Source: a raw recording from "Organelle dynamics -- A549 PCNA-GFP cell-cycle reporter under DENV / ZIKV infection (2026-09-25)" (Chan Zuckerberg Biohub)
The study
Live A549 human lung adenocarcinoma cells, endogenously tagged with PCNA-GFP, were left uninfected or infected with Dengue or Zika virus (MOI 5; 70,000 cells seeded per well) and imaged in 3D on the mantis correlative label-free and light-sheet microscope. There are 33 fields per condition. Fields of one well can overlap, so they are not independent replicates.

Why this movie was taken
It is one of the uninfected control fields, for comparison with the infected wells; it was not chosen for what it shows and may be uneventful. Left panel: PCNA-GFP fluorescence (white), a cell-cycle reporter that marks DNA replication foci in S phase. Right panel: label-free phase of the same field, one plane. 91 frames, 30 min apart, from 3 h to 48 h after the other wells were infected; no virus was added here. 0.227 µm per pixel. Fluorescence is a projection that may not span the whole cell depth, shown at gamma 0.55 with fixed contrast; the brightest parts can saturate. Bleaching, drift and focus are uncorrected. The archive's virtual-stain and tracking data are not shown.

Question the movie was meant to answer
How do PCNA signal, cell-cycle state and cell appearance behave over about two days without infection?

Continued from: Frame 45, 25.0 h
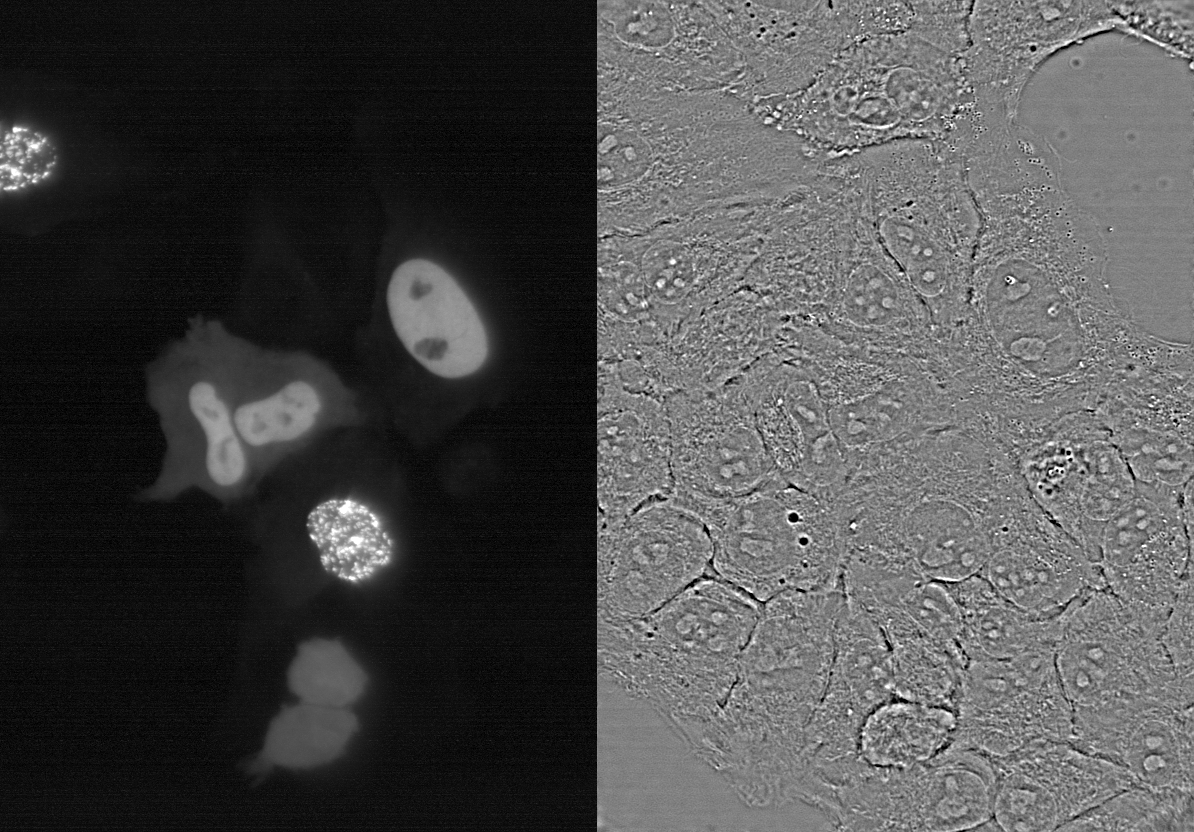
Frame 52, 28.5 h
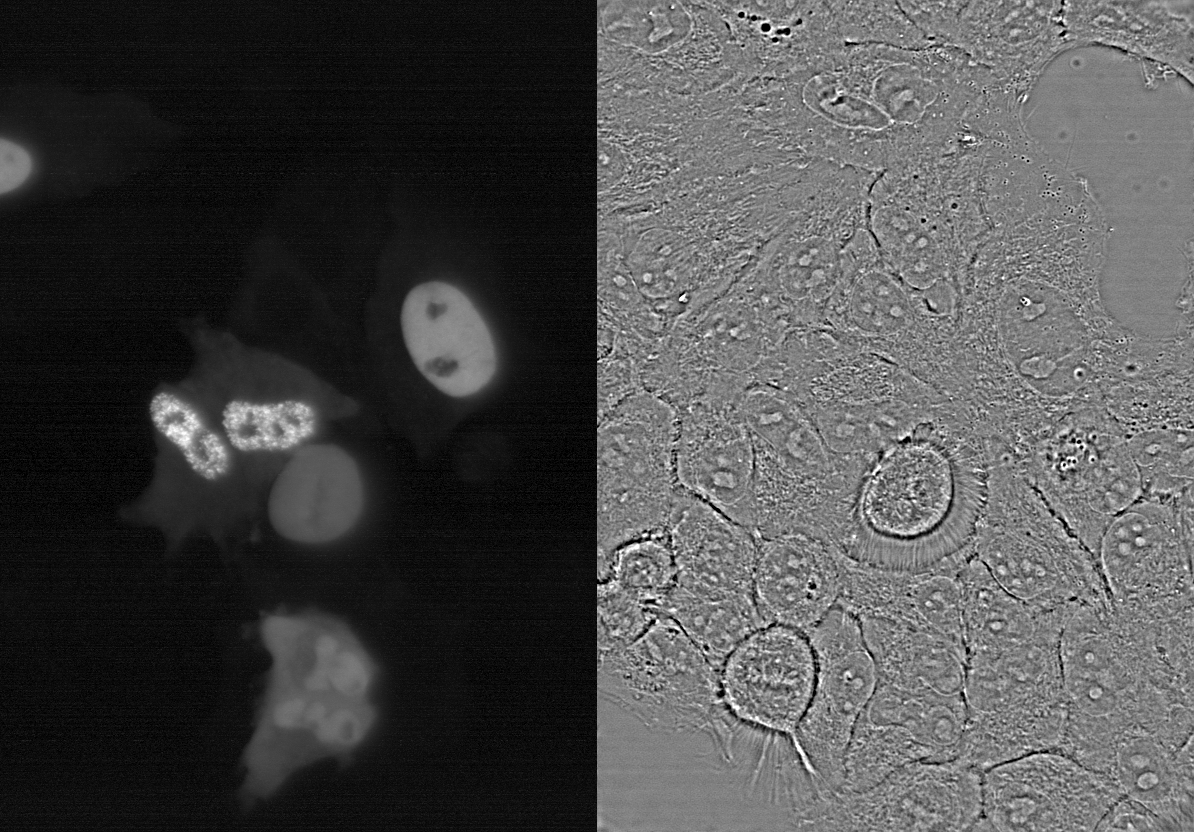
The middle cell finishes S phase and enters mitosis. Its late foci stand out at 25.5 h and unload into a smooth pool by 26.0 h; at 28.5 h it is round, ringed by retraction fibres, with a dark bar through its PCNA, probably a metaphase plate. S phase lasted about 13 h and G2 about 2–2.5 h. The upper-left nucleus loses its foci by 25.5 h and remains in G2.

The central pair enters S phase, about 7.5–8.5 h after division, so incomplete PCNA import did not prevent replication. Its right nucleus has foci by 27.0 h, the left only by 28.0 h. Nuclei sharing cytoplasm usually start together, so this lag weakens binucleation without excluding it.

The lowest cell's two daughter bodies respread into one outline by 26.0 h, with two clusters of rounded PCNA-bearing nuclear lobes and much PCNA still cytoplasmic. Overlapping daughters with misshapen nuclei would fit, and so would a regressed furrow; the outline alone cannot decide.

Reporter-negative cells at the lower left keep dividing: one is a rounded pair at 26.5 h, another contracts at 27.5 h and is paired at 28.0 h, and a third rounds with a plate-like band at 28.5 h, probably metaphase. The large right-hand nucleus stays smooth.

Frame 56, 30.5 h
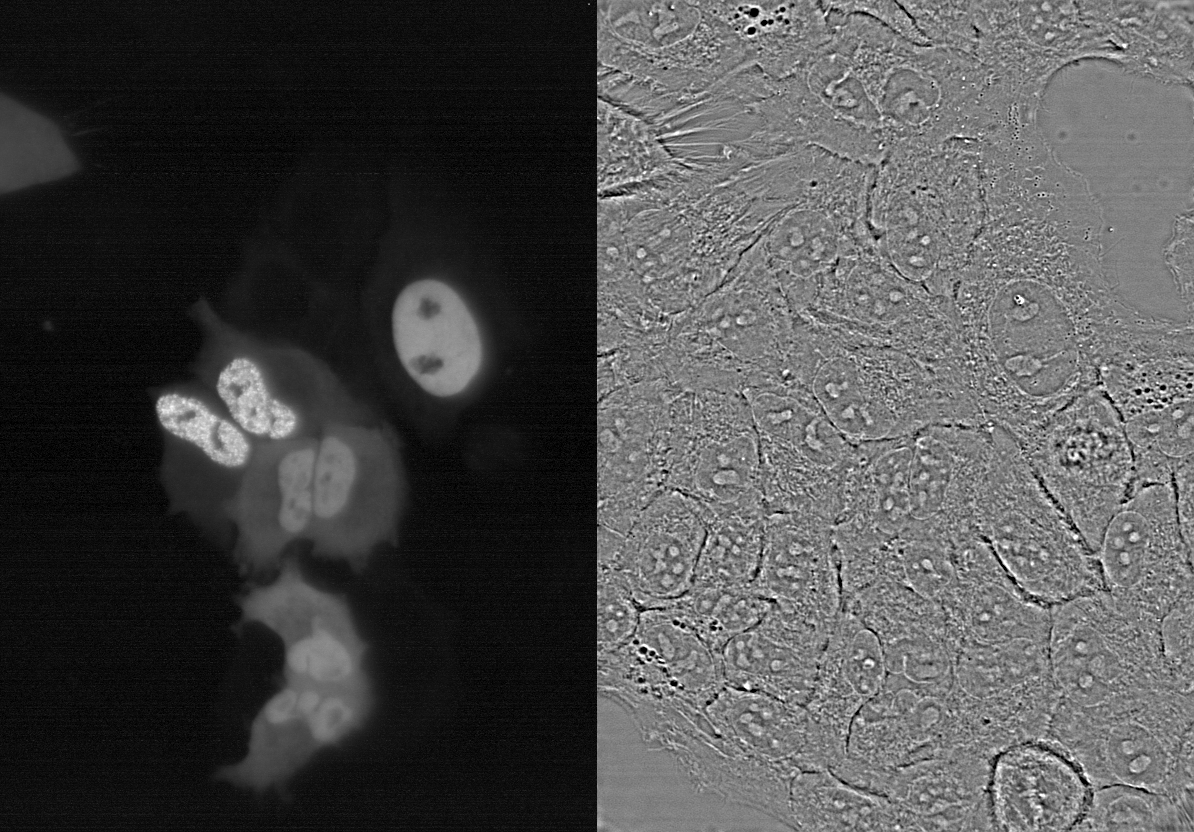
The middle cell finishes mitosis. By 29.0 h it is two blebbing bodies with PCNA re-entering each nucleus, and by 30.5 h its nuclei show small dark nucleoli while much PCNA remains cytoplasmic. The daughters respread with nuclei side by side and no clear cytoplasmic border. This repeats the central pair's behaviour, so slow import and closely apposed or overlapping sisters may explain both. The lowest cell's nuclear lobes now lie in two groups on a crescent-shaped outline, which favours two daughters, though their lobed or fragmented nuclei may reflect abnormal segregation or nuclear reassembly.

The upper-left cell probably enters mitosis at 30.5 h. PCNA abruptly fills its retracting body, which trails fibres. Its full cycle took about 23 h: G1 about 5 h, S 12.5 h and G2 5 h.

Both central nuclei continue replicating, with densely packed foci consistent with early S. The large right-hand nucleus stays smooth. At the lower edge, one reporter-negative cell contracts at 29.0 h and is paired at 29.5 h, and another rounds with a plate-like band at 30.5 h, probably metaphase.

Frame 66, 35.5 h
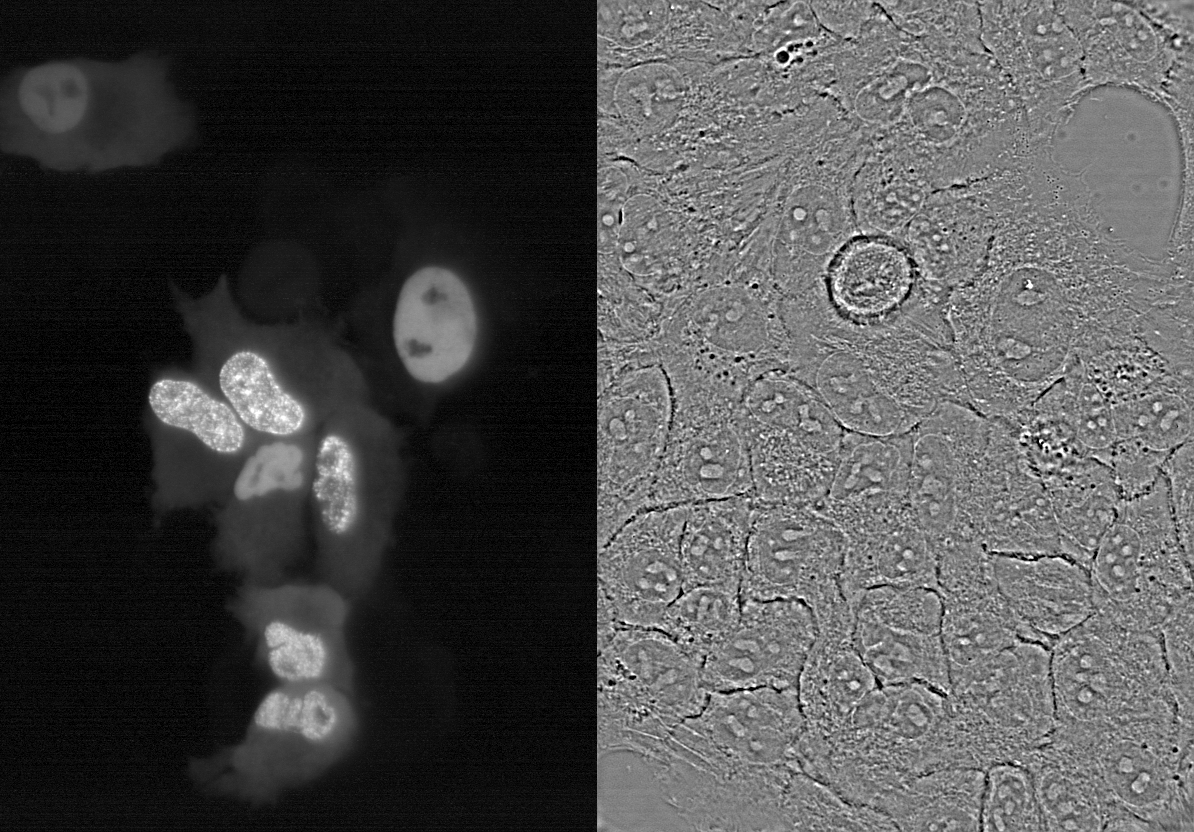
The replicating fraction grows as daughters of earlier divisions finish G1. In the lowest pair, PCNA loads into foci in the lower nuclear group by 32.0 h and the upper by 33.0 h, 7–8 h after division. The lobes within each group start together but the groups do not, as expected of two separate daughters, and their misshapen nuclei have not blocked S-phase entry. Their cytoplasmic PCNA fades slightly as nuclear PCNA brightens, so import continues and loading probably retains it.

The middle sisters draw apart, a cleft opening between them, so they completed cytokinesis. The right one gains foci by 35.5 h, about 6.5 h after division, while its sister remains smooth in G1. Both central nuclei still replicate.

The upper-left cell did divide: its blebbing daughter rebuilds a nucleus from 31.5 h and spreads in G1. The large right-hand nucleus remains smooth.

Cells with little or no reporter also divide: one above the centre contracts at 32.5 h, rounds at 33.0 h and is two bodies at 33.5 h, which become two nucleolated daughters. Beside them at 35.5 h, a different rounded, probably mitotic cell contains faint PCNA, so some apparently negative cells are weak expressers.

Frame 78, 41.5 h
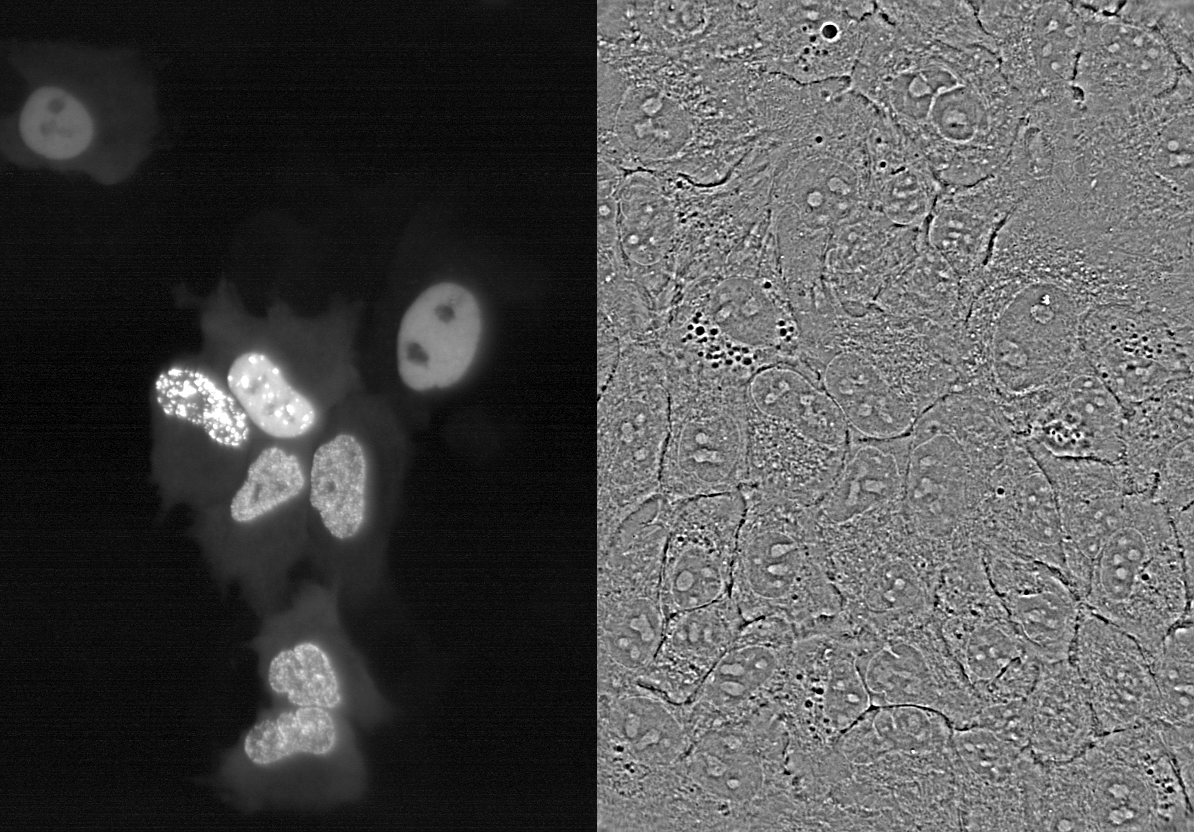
The two central nuclei reach the end of S phase in the order they began it. PCNA gathers into coarse foci in the right nucleus by 40.5 h, then mostly unloads, leaving a bright free pool with a few large late sites at 41.5 h, after about 14.5 h of replication. The left nucleus, which started about 1 h later, is still all coarse foci. The preserved lag further favours separate sister cells over binucleation.

The left middle sister enters S phase by 37.0 h, about 1.5 h after the right; both now show dense early-type foci. The lowest pair keeps replicating as its nuclei enlarge and the lobes look less separate. The upper-left daughter stays smooth about 10 h after division, so its G1 already exceeds its mother's 5 h. The large right-hand nucleus remains smooth.

Neighbours spread across the upper-right gap, closing it by about 41 h, while a reporter-negative cell at lower right forms a metaphase-like plate at 40.5 h and is two cells by 41.0 h, so crowding has not stopped division. A cell left of centre accumulates round perinuclear inclusions, possibly lipid droplets or vacuoles.

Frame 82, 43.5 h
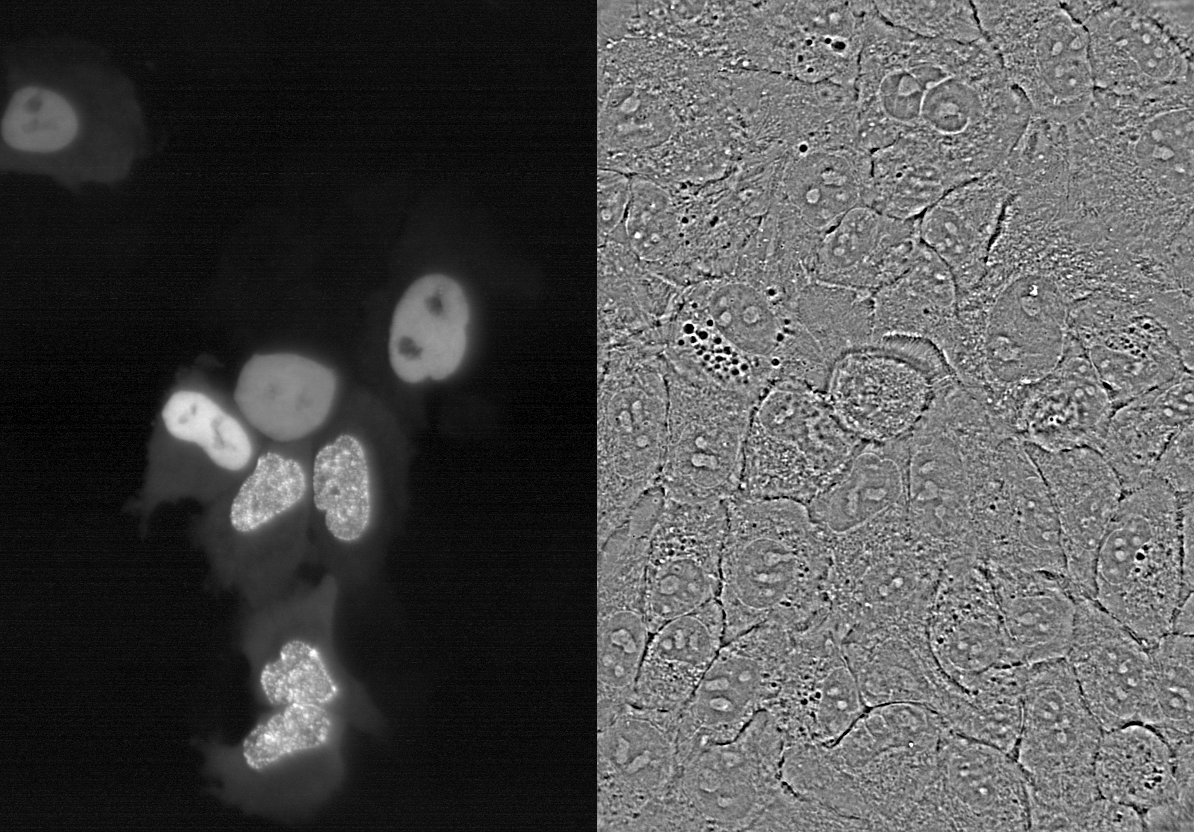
The right central cell enters mitosis alone, settling the earlier question: the central pair are separate sisters, not one binucleate cell. Its last replication sites fade by 42.5 h, leaving smooth PCNA around dark nucleoli. At 43.5 h PCNA evenly fills a rounded cell and its spread cytoplasm has withdrawn, leaving a fringe of fibres, so the nuclear envelope has probably broken down. Its S phase lasted about 15 h, G2 about 1–1.5 h and the whole cycle about 24.5 h.

Its left sister unloads PCNA about half an hour later and still confines it to the nucleus, placing it in G2. Its cell has drawn in and its nucleus looks coarser in phase, perhaps early chromatin condensation.

The middle sisters' foci become more distinct, and the lowest pair gains larger, brighter foci, especially at the rim, suggesting progress through mid S toward late S. The upper-left daughter, now about 12 h after division, and the large right-hand nucleus stay smooth.

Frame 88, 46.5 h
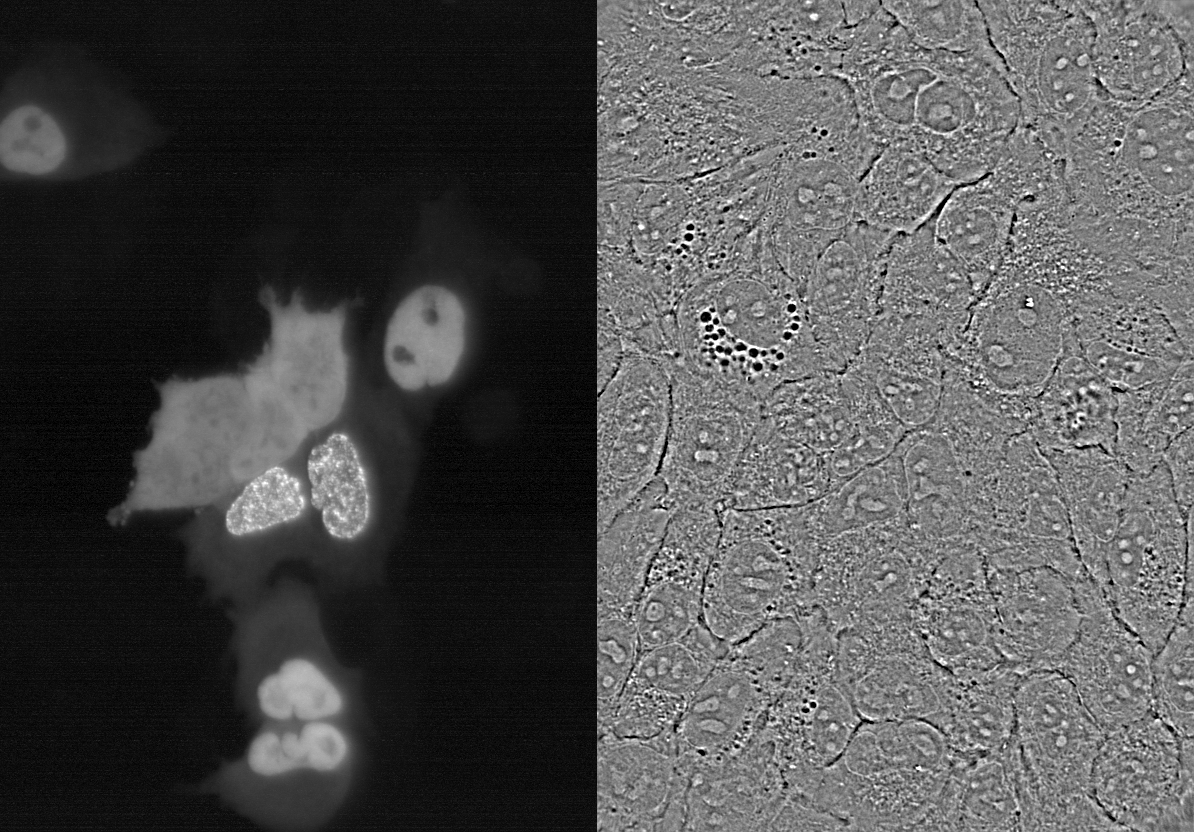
Both central sisters complete division, keeping the lag with which they replicated. The right one is two blebbing bodies at 44.0 h. The left loses its nuclear PCNA boundary at 44.5 h and is paired at 45.0 h, after roughly 14.5 h of S phase and 1.5–2 h of G2, for a cycle of about 25.5 h. All four daughters respread rapidly and phase shows nuclei with nucleoli, yet PCNA remains almost equal in nucleus and cytoplasm 1.5–2.5 h later. Import therefore lags behind the mother's division, where nuclear PCNA was already concentrated within about an hour; slow import or leaky envelopes could explain it.

The lowest pair finishes replication. Bright, separate late foci at 45.0–45.5 h unload in the upper nucleus by 46.0 h and the lower by 46.5 h, leaving smooth, lobed nuclei in G2. The lower started first but finished last, so S-phase length differs between sisters (about 14.5 versus 13 h).

The middle pair still replicates; the upper-left and large right-hand nuclei stay smooth.

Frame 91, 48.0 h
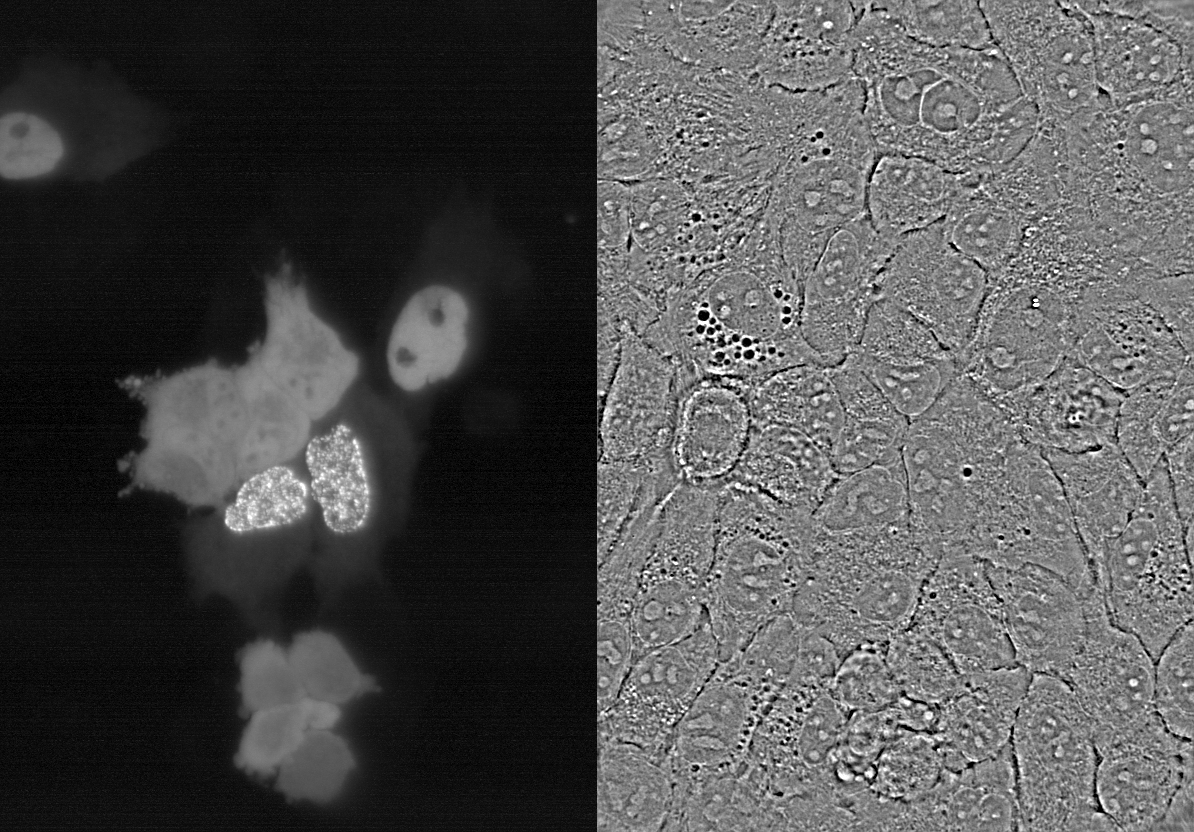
The lowest pair divides as two independent cells, so the lower cell's late finish to S phase only slightly delayed its mitosis. The upper one lets PCNA fill the cell at 47.0 h while its sister still confines it to the nucleus. By 47.5 h both are round with plate-like bands, probably metaphase, and by 48.0 h each is a blebbing pair. G2 lasted about 1 h and the cycle about 23 h. Their lobed nuclei therefore did not block plate formation or division, and the separate mitoses show that their mother completed cytokinesis.

The four central daughters still hold PCNA almost evenly in nucleus and cytoplasm 3–4 h after division, so the import delay persists, cause unknown. The middle pair's foci grow more distinct after about 11 and 12.5 h of replication. The upper-left daughter stays smooth after about 17 h, and the large right-hand nucleus after 45 h, which fits an arrest or a very long G1.

A reporter-negative left-edge cell probably divides, and another nearby rounds at 48.0 h: proliferation continues in this crowded, uninfected layer.

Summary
PCNA is a sliding clamp that loads onto replicating DNA. It forms foci in S phase, returns to a smooth nuclear pool in G1 and G2, and fills the cell when the nuclear envelope breaks down at mitosis. Five reporter-positive cells began out of step. The upper-left cell entered mitosis at 7.5 h, the central cell at 19.0 h, the lowest by 24.5 h and the middle by 28.5 h.

Their daughters mostly cycled again. S phase resumed about 5–8.5 h after division, and three complete lineages took about 23–25.5 h from mitosis to mitosis. The upper-left daughter divided at 30.5 h, the central sisters at about 43.5–45 h and the lowest pair at 47–48 h. The middle sisters were still replicating at 48 h. Sisters entered S phase 1–1.5 h apart. The large right-hand nucleus and the last upper-left daughter showed no replication. Cells without visible reporter divided throughout, some without fully rounding, and the open island became a nearly continuous layer.

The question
The movie answers it partly. In the cells that can be followed, PCNA state tracks the cycle well: foci at 3.0, 14.0 and 25.0 h, late coarse foci at 41.5 h, and cell-wide PCNA at 25.0 and 48.0 h. Phase agrees, with contraction or rounding, plate-like bands and blebbing pairs around mitosis, then respreading. S phase lasted about 12–15 h where both ends were seen, and G2 about 1–5 h. In HeLa cells, PCNA foci gave about 7 h and 2 h [PMC3447815].

Without infection, cells kept dividing as the layer filled (compare 3.0 and 48.0 h). The limits are one field, a handful of lineages, 30 min sampling and many cells without visible reporter. Smooth PCNA alone cannot separate G1 from G2, and this movie cannot show what infection changes.

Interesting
1. *Slow nuclear return of PCNA.* The four central daughters still held PCNA almost evenly between nucleus and cytoplasm 3–4 h after division, whereas their mother's division gave concentrated nuclear PCNA within about an hour. Another control field shows a similar delay after mitoses at 43–45 h, but in a third a cell dividing at 42.5 h concentrated nuclear PCNA within about an hour, so time or light dose alone does not explain it. Slow import or leaky envelopes could. The delay is clear; its cause is unknown. An NLS reporter, a lamin marker and reduced light exposure would test these.

2. *Non-replicating cells among cycling ones.* The large right-hand nucleus stayed smooth for 45 h, its PCNA dimming by about 30% (bleaching is uncorrected), and the upper-left daughter for about 17 h after its mother's G1 of only 5 h. Another control field holds a nucleus that stayed smooth from 3 to 31.5 h and then replicated, so a very long G1 remains an alternative to arrest. A CDK2 activity sensor, p21 staining and DNA content would distinguish long G1, quiescence, senescence and G2 arrest.

3. *Perinuclear inclusions.* A cell left of centre carries many round inclusions at 41.5 and 48.0 h, and others have smaller clusters. They could be lipid droplets or vacuoles, perhaps linked to crowding or ageing medium. Their presence is clear; their identity is a guess. BODIPY and LysoTracker, with medium changes, would test this and set a baseline for infected wells.

